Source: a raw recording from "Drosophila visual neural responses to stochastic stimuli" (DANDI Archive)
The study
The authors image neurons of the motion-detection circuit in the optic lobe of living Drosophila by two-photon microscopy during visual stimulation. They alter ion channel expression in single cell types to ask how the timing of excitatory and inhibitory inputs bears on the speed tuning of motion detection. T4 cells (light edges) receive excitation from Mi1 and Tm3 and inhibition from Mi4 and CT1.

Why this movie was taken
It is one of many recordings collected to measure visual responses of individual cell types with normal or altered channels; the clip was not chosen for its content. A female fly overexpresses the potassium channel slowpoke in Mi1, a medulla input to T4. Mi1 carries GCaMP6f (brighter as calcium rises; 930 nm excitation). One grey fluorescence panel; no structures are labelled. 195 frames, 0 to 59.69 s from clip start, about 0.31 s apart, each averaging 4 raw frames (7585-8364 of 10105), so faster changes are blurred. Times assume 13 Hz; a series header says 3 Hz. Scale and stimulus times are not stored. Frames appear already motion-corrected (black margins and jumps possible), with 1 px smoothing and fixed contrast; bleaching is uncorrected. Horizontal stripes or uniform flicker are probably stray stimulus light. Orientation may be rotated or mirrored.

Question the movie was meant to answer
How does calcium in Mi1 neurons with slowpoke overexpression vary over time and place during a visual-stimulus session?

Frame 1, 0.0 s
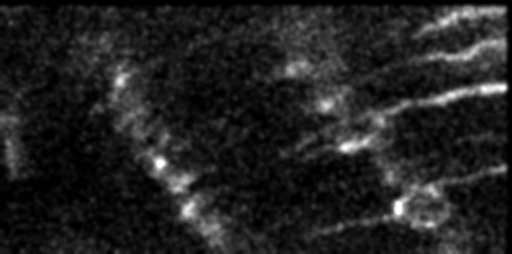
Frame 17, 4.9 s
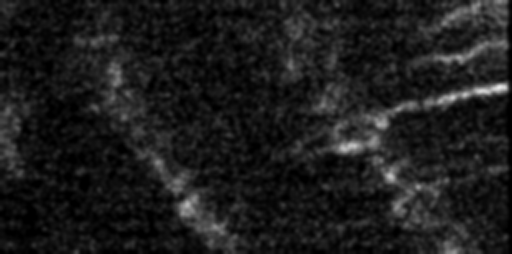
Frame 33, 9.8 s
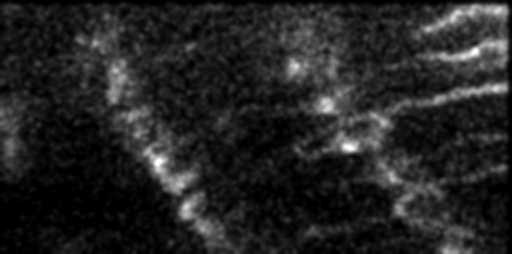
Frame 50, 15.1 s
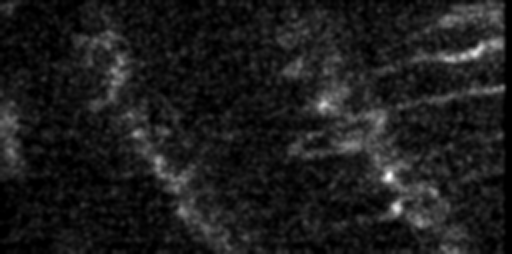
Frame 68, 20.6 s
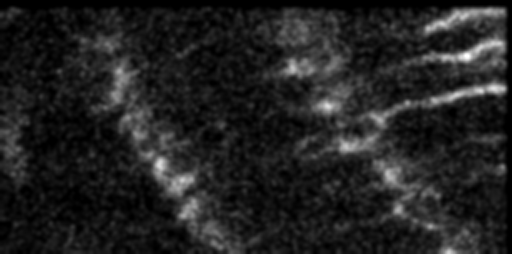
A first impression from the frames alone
Paired varicosities run in antiphase to neighbouring Mi1 arbors, with variable flares. The pair brightens while the deeper band is dim, near 6.8, 16.9, 26, 37, 45.8 and 55.7-58 s. The neighbours one column away brighten in the other half. The flares vary in size and number: a double flare at 55.4-56.0 and 57.8-58.2 s is the strongest, so this is not a fixed inverted copy of the shared signal. Columnar ON cells under a uniform flash should share polarity. The pair may therefore see a different part of the display, receive surround inhibition during the shared half, or enter focus as the other arbors leave it. The pair is also fairly bright at 51.4-51.7 s, so the antiphase is a bias.

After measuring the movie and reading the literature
One Mi1 column brightens while neighbours dim
In about five-second blocks when stray screen light suggests that a pattern was shown, most of these visual neurons dim, but one pair of swellings in a single column flares at irregular moments, and a second recording of the same fly shows this again, more weakly.

The tests that would settle the cause could not be run: there are no stimulus times, receptive-field map, depth series or red reference. What can be said concerns one pair of varicosities in one fly.

The movie alternates between two states about every five seconds. Faint row stripes, probably stray stimulus light, switch on in six blocks, and all six movies cycle likewise. In those blocks the deep band and nearby outer arbors fall to 43-76% of gap level, while the pair is above every gap in six of six (ratio about 1.3). Nine of nine flares fall in stripe-on blocks and none in gaps. Yet this is no mirror image: within blocks the pair is unrelated to the band or rises with it, the frame-by-frame correlation is at most about -0.2, and flares have no fixed delay. The event near 37 s is also a large flare of the loop cell below.

The flares belong mainly to one cell. In flare frames the pair's outer fibre, inner axon and a spot at the deep terminal brighten by 42-63%, against 9-22% for other band and outer spots and none for the adjacent bouton. However, fibres and terminal lack a significant block-mean rise, so opposite sign is shown at the pair and not for the whole cell. A second recording of the same field repeats this weakly: ratios 1.10 (p 0.026 and 0.12), eight of ten flares in stripe-on blocks, and co-flaring at the same distant spot. Lateral motion and bleaching do not explain it; axial motion is unlikely but not directly excluded.

The preferred reading is inference: during dynamic stimulation most Mi1 cells here lose the calcium they hold in the gaps, while this one receives local light increments or escapes suppression, probably because it looks at another part of the display. The first reader's first explanation is thus favoured, the focus explanation is unlikely, and inhibition during gaps has no support. A spontaneous or intrinsic difference remains a real rival.

The nearest paper opened, PMC10256145, reports that a moving or stochastic surround suppresses Mi1 calcium, so the dimming is of a known kind. I found no report of a lone column with opposite behaviour, but the source paper could not be read, and columns with different receptive fields are expected to differ. In the four other flies the sign ranges from mostly dimmed through mixed to mostly brightened, so it is not a fixed property of Mi1. Interest is modest: an exception in one fly with a probably ordinary cause.

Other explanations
1. Intrinsic or spontaneous difference between cells (channel, GCaMP or input level). For: no fixed delay; loop cell flares for about 4 s across a block end; 2 of 10 flares in gaps in the second recording. Against: 17 of 19 flares over both recordings are in on-blocks. About 0.25.
2. A changing surround suppresses the majority and this cell escapes. For: Mi1 calcium present before a luminance step is suppressed by a dynamic surround (PMC10256145). Against as whole account: explains dimming, not flares. Compatible with the leading account. About 0.15.
3. Focus or motion. For: no red reference; structure outside the pair differs more between states (0.932) than within (0.972/0.989), as differential dimming would also give; other arbors rise slightly in flare frames. Against: pair patch 0.983, about 0.1 px lateral difference, bouton and left blob unchanged in flares. Axial motion is not excluded directly. About 0.05.
4. Stray light added to the pair. Against: empty regions are no brighter in on-blocks (13 vs 13, 11 vs 14). About 0.01.
5. Surround inhibition of the pair in gaps (first reader). No positive evidence; within gaps the pair goes with the band (0.41-0.48). About 0.04.

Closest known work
PMC10256145 (opened), nearest: Mi1 GCaMP6f with a dynamic surround. Same: Mi1 calcium present before the step is suppressed by a moving or stochastic surround, like the majority's dimming. Different: mapped receptive fields, centred stimuli, no slowpoke manipulation; passages read report no lone column of opposite sign. What is left as new: one column, in one fly, that flares during the others' dimming.
PMC6823504 (opened): Mi1 voltage and glutamate at about 13 Hz with stochastic binary full-field stimuli. Different: indicators; passages read do not compare block sign between columns.
PMC13211874 (opened): Mi1 receptive fields with ternary bars; passages read give no neighbouring-column sign difference.
PMC8371135 (opened): contrast opponency in the OFF pathway; light polarity, not columns of one type.
PMC10882054 (not opened; abstract opening): variability between columns, of Tm9.

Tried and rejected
Continuous antiphase: rejected. 'The whole cell has inverted sign': not supported, since fibres and terminal have no block-mean rise. Circular-shift test of block means: poor null for a periodic signal, replaced by exact permutation. Fixed-delay flares: not found. Bleaching: gap means do not decline steadily. Residual-correlation specificity is imperfect: bouton 0.33 and bandtop 0.39 in the main movie, band187 0.54 and nbr350 0.47 in the second recording, against terminal 0.81 and 0.72. In gaps the fibres and terminal (0.38-0.44) stand out little from bandtop or bouton (0.39-0.40) in the main movie.
DATA HANDLING: averaging 4 raw frames blurs fast changes and may merge flares but cannot invert a block mean. The clip is 780 of 10105 raw frames, 6 cycles, so rates may not represent the session; a second clip of another session agrees in sign. A single plane means that depth changes are uncontrolled. Display clipping understates the largest flares (pairB up to 242). Searches on Mi1 surrounds and column differences gave no matching case.

